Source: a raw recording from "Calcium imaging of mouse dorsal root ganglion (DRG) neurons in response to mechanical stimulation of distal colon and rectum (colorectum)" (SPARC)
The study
The authors record calcium signals in whole dorsal root ganglia (DRG) still connected to the colorectum ex vivo, while stimulating the colorectum mechanically (distension, mucosal shear) and chemically, to characterize its sensory neurons and locate them in the ganglia.

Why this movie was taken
It is one of many recordings covering different ganglia, mice and stimuli; nobody chose it for what it shows, so it may be uneventful. L2 DRG, male, 20 weeks, zymosan group. Stimulus, read from the file name: mucosal shear (fluid flow along the colorectal lining); onset times not recorded. VGLUT2 sensory neurons express GCaMP6f (brighter when calcium rises); only a small share serve the colon. Widefield. Top: fluorescence as deposited, reduced in size. Bottom: same field, aligned, each spot's rise over baseline relative to its surroundings (black none, white 4%), lightly smoothed; it hides field-wide changes, and focus shifts, movement or debris can light it up; rings or crescents when tissue shifts are probably dust. 170 frames, one kept in 12, so brief events can be missed. No time stamps (complete recordings last about 30 to 35 s); scale not recorded.

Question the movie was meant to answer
Do any neurons in this ganglion change their calcium signal during mucosal shear, and if so which, when and where?

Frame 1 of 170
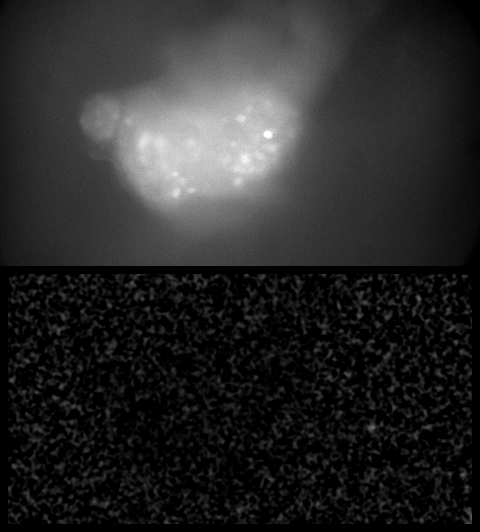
The L2 ganglion appears to be at rest, with no soma clearly above its baseline. It is a packed cluster of sensory cell bodies, each sending one axon branch to the periphery and one to the spinal cord. The hazy band leaving the ganglion is probably a nerve or root; the small round body at the opposite edge I can't identify. From other work, lumbar splanchnic afferents of the mouse colorectum have their somata mainly in T10-L1 ganglia [PMC6288476], so L2 lies at the edge of that supply. Flow over the lining should deform mucosal endings, open mechanically gated channels, probably including Piezo2, and trigger spikes; spikes reaching the soma open voltage-gated calcium channels, and GCaMP6f brightens. Zymosan, a yeast cell-wall preparation, makes mice hypersensitive to colorectal distension when given into the colon [PMC3477568], so the recording may probe a sensitized pathway.

Scattered somata stand out from the diffuse glow, one much brighter than the rest. That probably reflects strong GCaMP6f expression, high resting calcium or a shallow position, and says nothing yet about shear. The rise map holds only noise-like speckle across the ganglion; its one faint spot lies outside the tissue, so it is not a neuronal response. Mucosal afferents make up only about 4% of mechanosensitive splanchnic colonic afferents [PMC6288476], so I would expect isolated responders, if any.

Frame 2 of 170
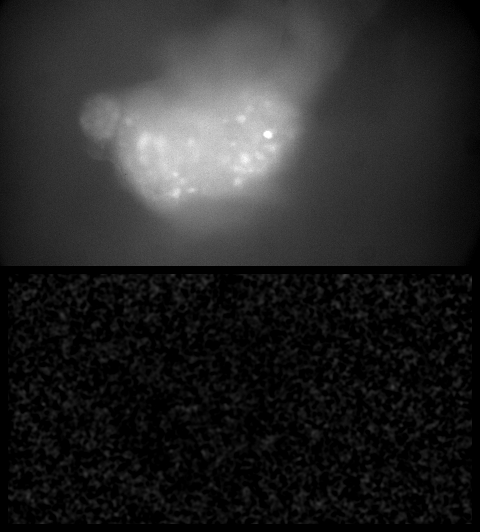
The ganglion stays quiet over this interval, with no soma raising its calcium signal convincingly. The brightest neuron and the clusters of moderately bright somata keep the same pattern, and the rise map over them remains speckle. A diffuse patch near the ganglion margin beside one of these clusters is slightly stronger than its surroundings, but it amounts to well under 1% and outlines no cell, so I would not count it as a response. The spot outside the tissue has faded, which supports leaving it out.

If the recording has the usual length, the two frames are about 0.2 s apart. GCaMP6f signals in sensory somata generally decay over several tenths of a second or longer, so a strong burst of spikes between the frames would probably have left some residual brightness, while a single spike could go undetected. Shear may not have begun, or it may not yet be driving visible neurons in this ganglion; without an onset time, this silence cannot separate the two.

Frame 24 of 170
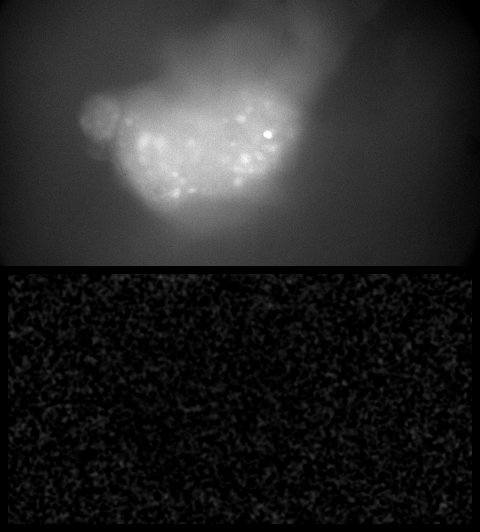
The ganglion's neurons remain at rest through this interval, roughly 4 to 5 s if the recording has the usual length. The brightest soma and the clusters around it keep their pattern, and no compact, cell-sized rise outlines a firing neuron.

The faint patch at the ganglion margin stays for much of this time at about half a percent, weaker than the few-percent rises used to call spikes in this kind of preparation [PMC6513768]. It sits at the steep tissue edge with no distinct soma under it, so a small difference in tissue position or focus explains it at least as well as calcium in an out-of-focus neuron. A shallow dimming of 1 to 2% also passes over the margin and the small somata beside it for under a second around frames 13 to 17, while the opposite side of the ganglion keeps its brightness. That is probably a shadow from something drifting above the tissue, and the patch's return afterward is recovery from it, not a new response.

A strong, sustained spike train would probably have stayed visible across samples. Either shear has not started or it is not strongly driving the neurons visible here; brief, weak firing could still be missed.

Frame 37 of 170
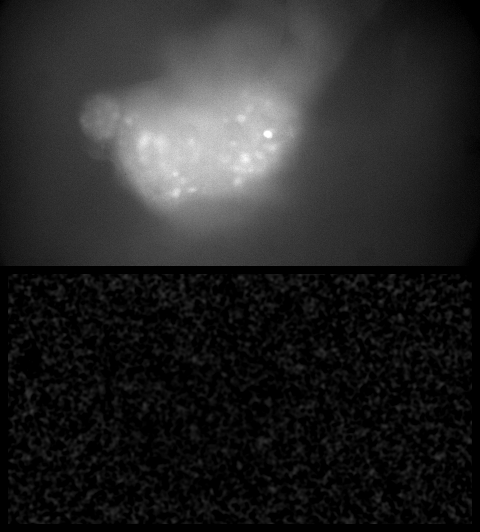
The ganglion begins to move rhythmically in this interval, the first sign that the stimulus may be acting, but no soma shows a convincing calcium rise. It was almost still until about frame 30; from about frame 32, roughly 6 s in at the usual length, it jerks back and forth by a few percent of a bright soma's width. Another shear recording of this same ganglion develops the same rhythm, while its two distension recordings show drifts and jumps instead, so this is probably pulsatile flow tugging on the attached tissue. It does not time the flow exactly.

As the pulsing starts, the signal over the larger, blurred somata near the small round body begins to flicker by about 1%. It dips below rest as well as rising above it and spreads as a diffuse halo over neighbouring cells, which points to tissue or focus movement more than to spikes. The faint margin patch also comes back weakly, without outlining a cell.

Mucosal afferents are described as silent at rest and firing a brief burst when the mucosa is deformed [PMC6288476]. No burst stands out here, nor any spontaneous discharge earlier. The brightest neuron's centre is at the top of the displayed range, so a further rise in it could be hidden.

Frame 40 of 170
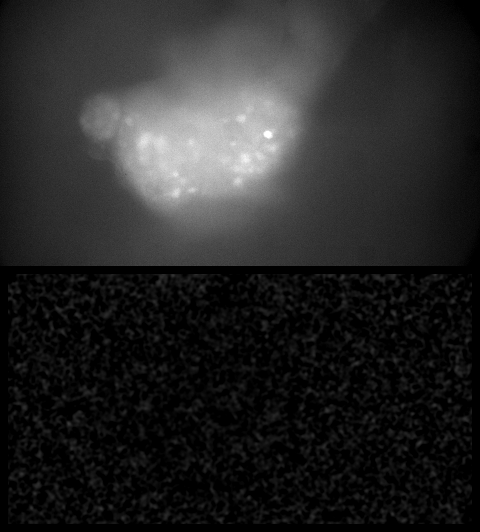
The ganglion's neurons show no convincing calcium response over roughly another 0.6 s, assuming the usual recording length, although the tissue keeps pulsing and flow has therefore probably begun. No well-focused soma shows a compact rise. Over the blurred somata near the small round body the signal drops below its resting level and recovers within a sample or two, in step with the pulsing tissue more than with any lasting calcium rise.

The speckle is, if anything, fainter over the bright ganglion than over the empty field, as expected where more light makes the relative noise smaller. A rise of about 3% in a well-focused soma should therefore stand out, which makes strong firing in the visible neurons unlikely here. Rises near 1%, such as a single spike or activity in a deep cell whose signal is diluted by out-of-focus glow, could still be missed. If flow is on, it may be acting on endings whose cell bodies lie out of view or in other ganglia.

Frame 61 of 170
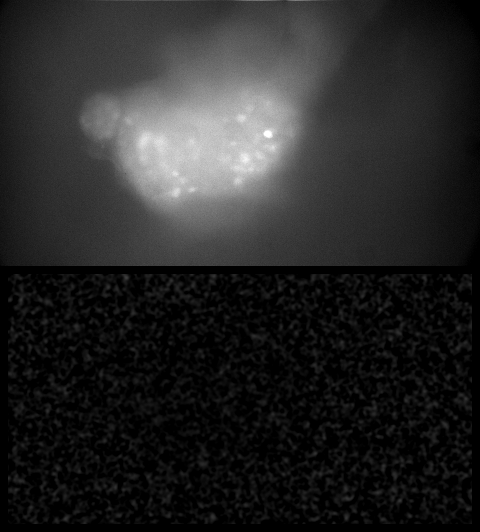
The ganglion's well-focused neurons remain quiet for about another 4 s, assuming the usual recording length, while the whole ganglion keeps jerking in the rhythm that probably comes from the flow. No well-resolved cell body develops a compact calcium rise that lasts across samples, and the brightest neuron and the groups around it keep their pattern.

The blurred somata near the small round body flicker most strongly now, swinging about 1.5% above and below their mean, sometimes from one extreme to the other in a single sample. At least two neighbouring cells swing together, a halo several cells wide follows them, and a fainter strip beside them changes the opposite way. That pattern fits tissue rocking through the focal plane. Spikes locked to each flow pulse are not fully excluded, but calcium should add a rise above rest instead of equal dips below it.

If flow is on, it is probably not producing sustained firing in the well-focused neurons. A mucosal afferent could fire only a few spikes at flow onset, and so small a signal could fade between samples. These neurons may also serve skin, muscle or other viscera, as most L2 neurons do. Ganglion-wide changes escape the rise map, but the raw ganglion fluorescence only declines slowly.

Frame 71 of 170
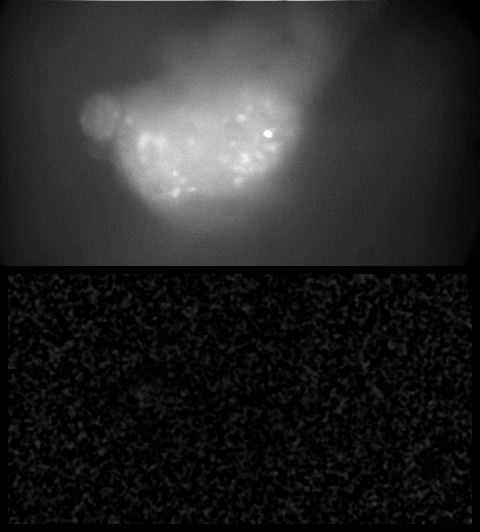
The ganglion's well-focused neurons show no convincing calcium response over about 2 s more, assuming the usual recording length, and the faint rise that ends the interval is probably not firing. It lies around the larger, blurred somata near the small round body, which have flickered since the tissue began to pulse. It resembles another beat of that flicker, lacks a cell outline, and comes while the whole field is also slightly brighter.

The clearest change is not neuronal. Around frames 67 and 68 the tissue-free field darkens by up to about 6% and the ganglion by under 2%, then both recover within about half a second, with the somata looking a little crisper meanwhile. Light lost mostly from the empty field is scattered haze, probably because fluid or out-of-focus tissue moved, and a brief loss of haze raises the contrast of bright cells without calcium entering them. The brightest neuron and its neighbours show no rise of their own. If flow is on, as the continued pulsing suggests, it is still not visibly recruiting these neurons.

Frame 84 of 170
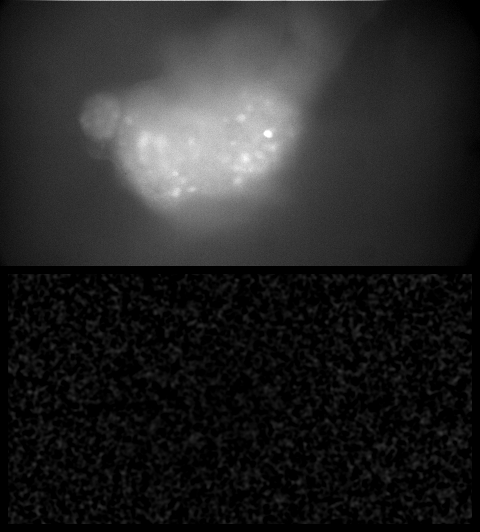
The ganglion's well-focused neurons show no convincing response over roughly another 2.5 s, assuming the usual recording length. The patch over the larger, blurred somata near the small round body falls below its mean within one sample, then returns and drops again several times while weakening. It never becomes a compact, lasting signal, so sustained firing there is unlikely. The repeated swings are best explained by tissue rocking with the flow rhythm; weak spikes timed to the pulses remain possible but are not needed.

The brightest neuron and the clusters beside it also show no lasting rise. About half the recording has now passed, and the ganglion has been pulsing for roughly 10 s, so flow has probably been on for that long without strongly and persistently driving the neurons that are well resolved here. That fits a ganglion view with few or no colon-serving mucosal afferents, which are rare in the splanchnic pathway from other work [PMC6288476].

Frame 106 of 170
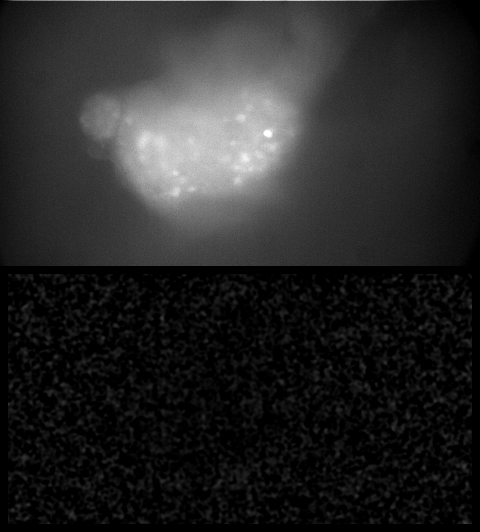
The ganglion's well-focused neurons stay quiet for roughly another 4 s, assuming the usual recording length, although the rhythmic tugging on the tissue has grown. The brightest soma and the small somata around it keep their pattern, and none develops a compact rise that persists between samples. The blurred group near the small round body still lights up faintly for single beats, most clearly near frame 86, but its swings are about half as large as before although the tissue moves more. The flicker therefore depends on where the tissue sits as well as how far it moves, as focus or edge effects would. A response that adapts to continued flow would also shrink, so this does not settle it.

More than 60% of the recording has now passed. Sustained shear-evoked firing in the well-focused neurons would probably have shown by now if the pulsing marks flow, because repeated spikes keep calcium entering faster than the soma clears it. A few spikes from a rapidly adapting afferent, or responders deep in the ganglion, remain possible.

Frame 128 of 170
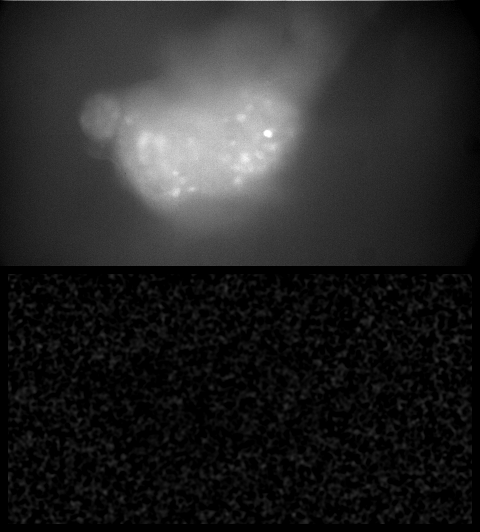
The ganglion's neurons stay quiet for roughly another 4 s, assuming the usual recording length, so about three-quarters of the recording has passed without a convincing calcium response. The brightest soma and the small somata around it keep their pattern, and none shows a compact rise that persists. Over the blurred group near the small round body, faint patches come and go with the same small swings as before. The whole ganglion keeps pulsing, now by up to several percent of a bright soma's width, so flow has probably been tugging on the preparation for close to 20 s.

The continued silence makes a delayed response to flow less likely, including one that builds slowly as sensitized endings are recruited. The simplest guess is that the well-resolved neurons do not serve the sheared mucosa, or that flow leaves their endings below spike threshold.

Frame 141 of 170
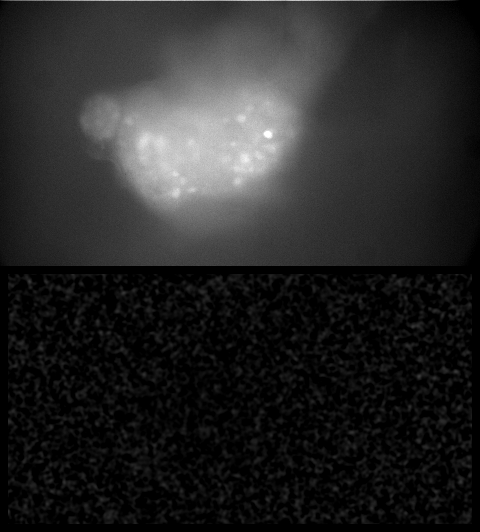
The ganglion abruptly stops pulsing between frames 138 and 139 and settles close to where it lay before the rhythm began, so the flow has probably just ended. Its neurons show no convincing calcium response in the last seconds of pulsing or in the first half second after it. The rhythm had lasted about 20 s at the usual recording length. Its sharp stop supports a switched external source such as the flow over drift or spontaneous contraction, although nothing in the movie reports the flow directly.

No soma develops a compact rise that persists. Faint, diffuse patches wander near the small somata at the ganglion edge for about a second while the pulsing lasts, and one brief beat appears over the blurred group near the small round body; these outline no cell and are gone once the tissue is still.

More than 80% of the recording has now passed. What remains open is a late or off-response, or spikes too few to resolve.

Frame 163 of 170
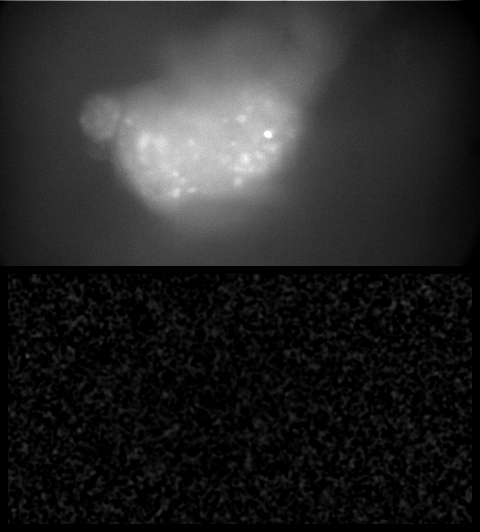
The ganglion's neurons stay quiet for roughly another 4 s, assuming the usual recording length, and the tissue itself is now nearly still, so this interval probably follows the flow. The brightest soma, the small somata around it and the blurred group near the small round body all hold their pattern, and no cell-sized rise persists over any of them. The blurred group's flicker has also settled with the motion, which supports movement as its cause, although pulse-locked firing would have stopped too. The raw fluorescence shows no ganglion-wide brightening beyond a fraction of a percent.

No neuron fires a visible burst when the flow apparently ends, and there is no slow after-discharge. The best answer for this ganglion is no detectable shear response among the well-focused neurons. My guess is that few or none of them serve the sheared mucosa. Zymosan treatment does not change that reading: sensitization can lower an ending's threshold, but only in neurons that innervate the colorectum. Responders firing only a few spikes, or lying deep in the ganglion, remain possible.

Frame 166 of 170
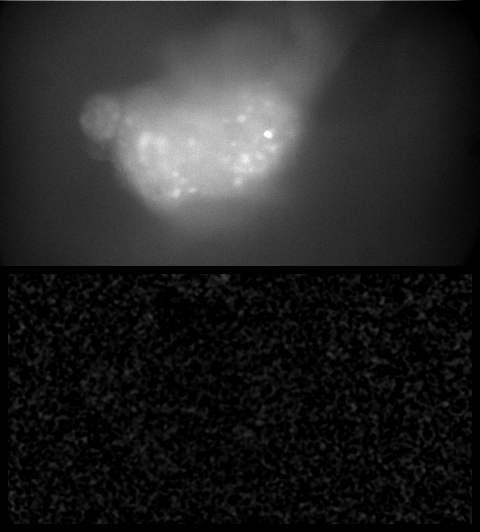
The ganglion's neurons remain essentially quiet over the last 0.6 s or so, assuming the usual recording length, and no soma shows a convincing calcium rise. A very faint, diffuse patch lies over the small somata clustered below the brightest neuron in the last two samples. It is barely above the speckle and outlines no single cell, so I would not call it firing.

The haze around the tissue drops at the same time: the empty field loses about 5% of its light and the ganglion about 1%, and the tissue shifts slightly. With less scattered light, closely packed somata and the small round body gain contrast and look sharper without calcium entering them, which is the likelier cause of the patch. Weak spiking in one cell is possible, but would need to grow into a compact, lasting rise to be believed, and few samples are left. The reading stays the same: no detectable shear response among the well-focused neurons, with the flow probably already over.

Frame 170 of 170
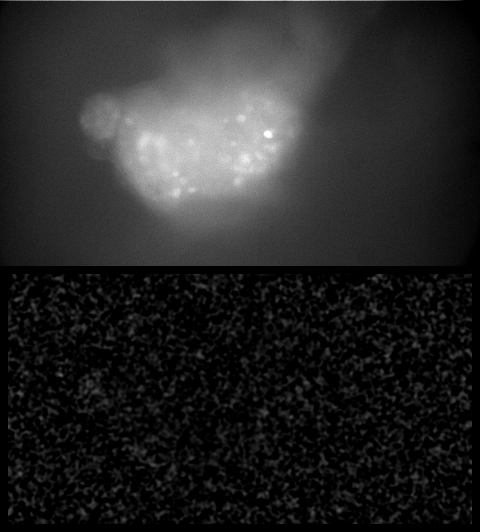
The ganglion's neurons reach the end of the recording without a convincing calcium response. The faint patch over the small somata below the brightest neuron has faded instead of growing into a cell-shaped signal, so it gives no support for firing there. A weak, grainy rise now lies over the small round body and has been building over the last samples. It is probably not calcium: the body's own fluorescence has fallen slightly while the empty field around it lost several times more light, so the body stands out only by comparison. The final speckle is stronger everywhere, including the empty field, so it is noise and not late activity.

The movie's answer is therefore no detectable shear response among the well-focused neurons. My guess is that few or none of them serve the sheared mucosa, as expected when colon afferents are a small share of L2 neurons and mucosal ones are rare in the splanchnic supply [PMC6288476]. The rhythmic motion gives a probable flow period, but without a recorded onset or a positive control the movie cannot show that these neurons are insensitive to shear, and brief, weak or deep responses remain possible.

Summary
The L2 ganglion holds sensory cell bodies whose peripheral axons run to skin, muscle and viscera, including, for a few at most, the colorectum. From other work, flow over the lining should deform mucosal endings, open mechanically gated channels and trigger spikes. Spikes reaching the soma admit calcium, and GCaMP6f brightens. Here the well-focused neurons stayed close to rest throughout. Times assume the usual length, about 0.2 s per frame. The ganglion lay almost still until about frame 30, jerked rhythmically from about frame 32 to 138 (roughly 6 to 26 s), then stopped abruptly. Another shear recording of this ganglion does the same and its two distension recordings do not, so this probably marks the flow. The larger, blurred somata near the small round body flickered by up to about 1.5% from frame 34, most strongly until about frame 80, and settled when the pulsing stopped. A patch of about half a percent at the ganglion margin came and went from frame 2 until about frame 45. Drops in scattered haze (frames 67-68 and from 164) briefly raised contrast. None of these became a compact, lasting rise.

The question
No neuron convincingly changed its calcium signal, so I can name no responder. The probable flow period, frames 32 to 138, is inferred from motion; shear recordings from two other mice do not show the same sustained rhythm. Within it the well-focused somata show no rise of 2% or more above their surroundings. Test rises of 3% would nearly all have been seen, those of 2% mostly, and those of 1% hardly ever, so strong, sustained firing is unlikely. A shear recording from a T12 ganglion does show a compact, cell-sized rise of just under 2% that decays over a few samples, so small real responses exist and some could be missed here. Brief firing between samples, deep responders and a rise in the brightest soma, which is at the display ceiling, also remain possible. The flicker over the blurred somata is the one candidate I cannot fully exclude. The movie cannot separate insensitivity to shear from damaged axons or neurons that do not serve the mucosa.

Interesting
1. The blurred somata flicker only while the tissue pulses. They dip as well as rise, swing together, and a neighbouring strip changes the opposite way, which favours rocking through focus; a weaker flicker appears there in the other shear recording. Pulse-locked spikes would need a full-rate recording with a calcium-independent reference signal, or a calcium-channel blocker, to exclude.

2. No convincing discharge appears before, during or after the probable flow, although the animal is in the zymosan group. Mucosal afferents are normally silent at rest, and they are only about 4% of mechanosensitive afferents in the mouse splanchnic supply, whose somata lie mainly in T10-L1 [PMC6288476]. Sparse supply to L2 is therefore the simplest guess. Retrograde tracing from the colorectum with shear recordings at T13, L1 and L2 in zymosan and control mice would test it.

3. One soma far outshines the rest and stays steady as far as the display ceiling allows. It could have high GCaMP6f expression or chronically raised calcium from injury; I cannot choose between them. Calcium-independent excitation near 410 nm, a viability dye and a final high-potassium challenge would help, at an exposure that avoids saturation.

